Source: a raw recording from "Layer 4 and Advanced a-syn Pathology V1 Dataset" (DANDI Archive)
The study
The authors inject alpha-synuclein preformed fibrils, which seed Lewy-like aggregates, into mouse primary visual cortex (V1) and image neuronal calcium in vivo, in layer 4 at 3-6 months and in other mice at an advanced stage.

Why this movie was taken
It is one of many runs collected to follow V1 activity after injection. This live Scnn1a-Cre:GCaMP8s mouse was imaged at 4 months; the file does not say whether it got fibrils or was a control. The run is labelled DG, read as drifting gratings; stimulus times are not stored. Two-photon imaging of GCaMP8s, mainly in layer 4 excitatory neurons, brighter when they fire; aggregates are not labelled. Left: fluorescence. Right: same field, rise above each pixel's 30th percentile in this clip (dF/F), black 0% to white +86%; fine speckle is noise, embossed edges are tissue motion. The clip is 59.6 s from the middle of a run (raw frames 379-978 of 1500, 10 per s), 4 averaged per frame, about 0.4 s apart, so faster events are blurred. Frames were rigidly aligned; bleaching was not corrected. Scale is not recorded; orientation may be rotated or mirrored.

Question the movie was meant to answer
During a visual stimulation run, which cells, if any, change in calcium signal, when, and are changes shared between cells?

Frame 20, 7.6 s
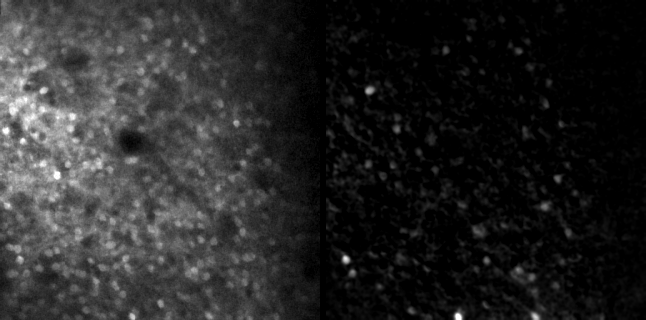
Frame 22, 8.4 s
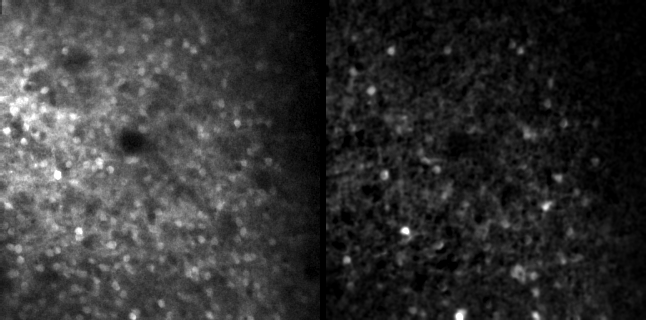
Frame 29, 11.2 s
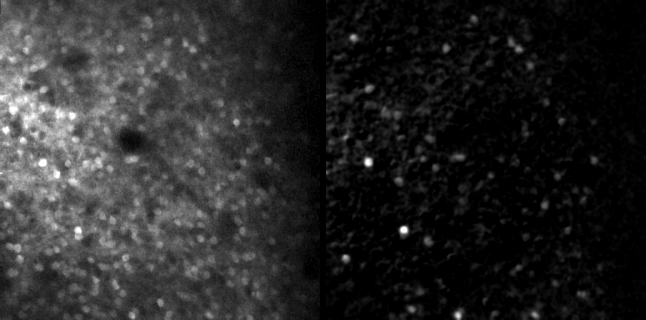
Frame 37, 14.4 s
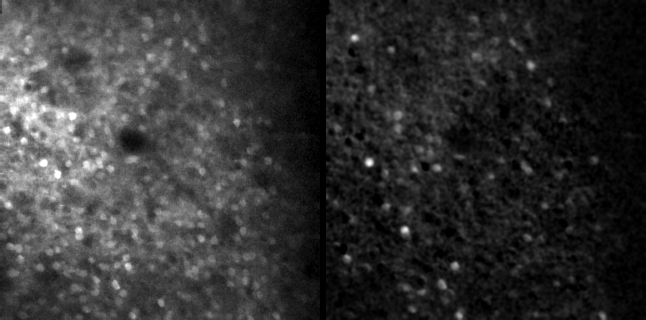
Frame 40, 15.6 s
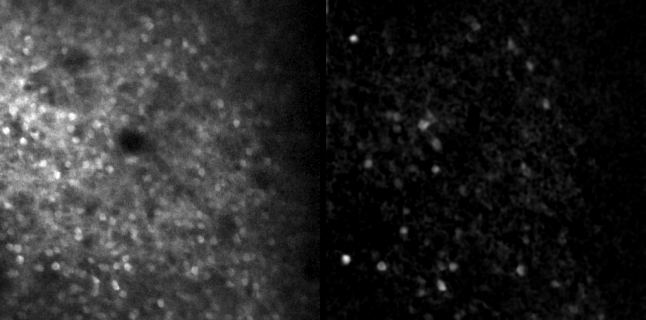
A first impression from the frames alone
A neuron peaks four times in a row when the surrounding neuropil is near its low, then drops out of the rhythm. Frames and notes: this soma peaks near 7.2, 11.2, 15.2 and 19.6 s. The field-wide haze has its lows near 7.2-7.6, 11.2, 15.6 and 19.6-20.4 s. The cell is therefore in near antiphase with the diffuse signal, which the notes never connected. A rise during a general drop cannot come from neuropil contamination or from brighter illumination. It is not evident at the same site at 23.6 s or in the later sampled low frames, so the locking may last only about four cycles. Established: mouse V1 contains grating-offset responses and cells suppressed by contrast. Inference: this neuron could fire at stimulus offset, in the blank period, or when released from suppression, and then adapt or be affected by a change of state or focal plane. A late response to each grating is also possible, because the stimulus phase is unknown.

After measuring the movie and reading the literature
One visual cortex cell peaks after the rest
In mouse visual cortex, one neuron brightens late in a steady 4-second cycle in 14 of 15 cycles, about 2 seconds after most rhythm-following cells, and is late again in a second recording; it may be responding when each visual pattern ends, but the stimulus times needed to prove that are missing.

What cannot be tested comes first: stimulus times are not stored, so whether this neuron answers the end of a grating is unproven.

What is seen is a real cell with a steady beat. The soma near the lower left (x=20, y=257) brightens by 41-75% at 7.2, 11.2, 15.2 and 19.6 s, as the first reader said. It does not then drop out: 14 of 15 cycles over the minute are late in a 4 s cycle, and the last 40 s, which played no part in choosing the cell, keep the same phase (p=0.0005). None of 5,000 autocorrelated surrogates was as consistent. Its size does fall, almost to nothing in three cycles.

The link to the haze is looser than claimed. The cell lags local neuropil by 1.2 s, starts rising while the haze is high, and shows no significant zero-lag anticorrelation. It follows the main group of locked cells by 2.0 s (CI 1.8-2.2).

The cycle is probably the grating trial. It is clear in 3 of 4 DG runs, weak at best in the fourth, and 0 of 2 spontaneous runs contain a cell locked at p<0.001. In the one other run where the same tissue can be found, about 113 px away, the site is late in 13 of 15 cycles.

Several results narrow this. In that second run the lag is shorter, 1.35 s (CI 1.0-1.7), it shifts with the neuropil coefficient, and automatic detection missed the cell. The neighbour is late in 11 of 15 cycles of each run but fails correction for 232 cells. Nor is the cell alone: at a looser threshold 9 of 78 locked cells lag the main group by more than 0.8 s. Sharpness also follows the cycle, although focus and motion explain only 5% of this cell's variance.

An offset or blank-period response remains the best single account (about 58%, inferred), a late response to the grating the main rival (about 30%). Averaging four raw frames blurs timing to 0.4 s but cannot make a 4 s rhythm; the 60 s excerpt may hide later changes.

The nearest paper opened, PMC4537103, already shows delayed activity after a flashed grating in mouse V1; clustered OFF responses are known too. What is left is one repeatable late cell and a trial period of about 4 s inferred from files that do not store it. With treatment unknown, it says nothing about alpha-synuclein.

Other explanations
1) Late or delayed response to the grating itself (slow build-up, or drift reaching the receptive field late). For: stimulus phase unknown; 1.35 s lag in the second run; intermediate-phase cells exist, so phases may be graded rather than two classes. Against: sharp rise about 2 s after the main group in the main run. About 0.30.
2) Focus, motion or neuropil artefact. For: sharpness also follows the 4 s cycle (r=0.60); second-run phase depends on the neuropil coefficient. Against: 5% of variance explained, soma-shaped maps, late phase even with no neuropil subtraction (3.18 and 2.39 s). About 0.05.
3) Spontaneous rhythm near 4 s, or another trial-locked factor such as movement or pupil change. Against the first: surrogates and repeat. The second cannot be tested; no behaviour is stored. About 0.07 together.
4) The first reader's four-cycle bout ended by adaptation, state or focal change: the timing does not end. Bleaching, adaptation or direction order could still explain the fall in amplitude.

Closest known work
Nearest: PMC4537103 (passages opened): awake mouse V1 L2/3 neurons show a long-delayed reactivation hundreds of ms after a flashed grating, lasting about 2 s. Same: activity late after a grating. Differs: brief flash, early response in the same population, L2/3. Left as new: only this individual Scnn1a-labelled cell and its repeat.
PMC9072422 (passages opened): luminance ON and OFF responses cluster in mouse V1. Differs: receptive-field mapping, not grating offset; two cells do not test clustering.
PMC6971207 (passages opened): Scnn1a-Cre layer 4 calcium responses to gratings; no offset cells in the passages read.
PMC5519560 (passages opened): grating-driven neuropil coherent over the field; no out-of-phase cells in the passages read.
PMC8655498 (passages opened): V1 responses to perturbation of drifting gratings, mid-trial.
PMC7092962 (opened): no match to the offset terms searched.
PMC8643497 (passages opened): alpha-synuclein mice; no offset responses in the passages read.

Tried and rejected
Claims withdrawn on recheck: that the pair is unique (at r>0.5, 9 of 78 locked cells in the main run and 9 of 60 in the second lag the main group by over 0.8 s; over 1.2 s, 5 of 78 and 3 of 60) and that both cells repeat equally well (B fails correction). No detected cell passes both r>0.65 and a lag over 1.2 s in the three other DG runs. Zero-lag anticorrelation with neuropil was not significant. A 113 px registration shift looked implausible and was kept after template matching.
Could not be run: stimulus alignment, direction tuning, behaviour, 10 Hz traces, and the other 90 s of the run. The excerpt could hide a change in rhythm outside 60 s; averaging four raw frames limits timing to about 0.4 s but cannot create a 4 s cycle. The 30th-percentile baseline and display scaling affect the right panel; measurements were made on the left, converted back from display gamma.

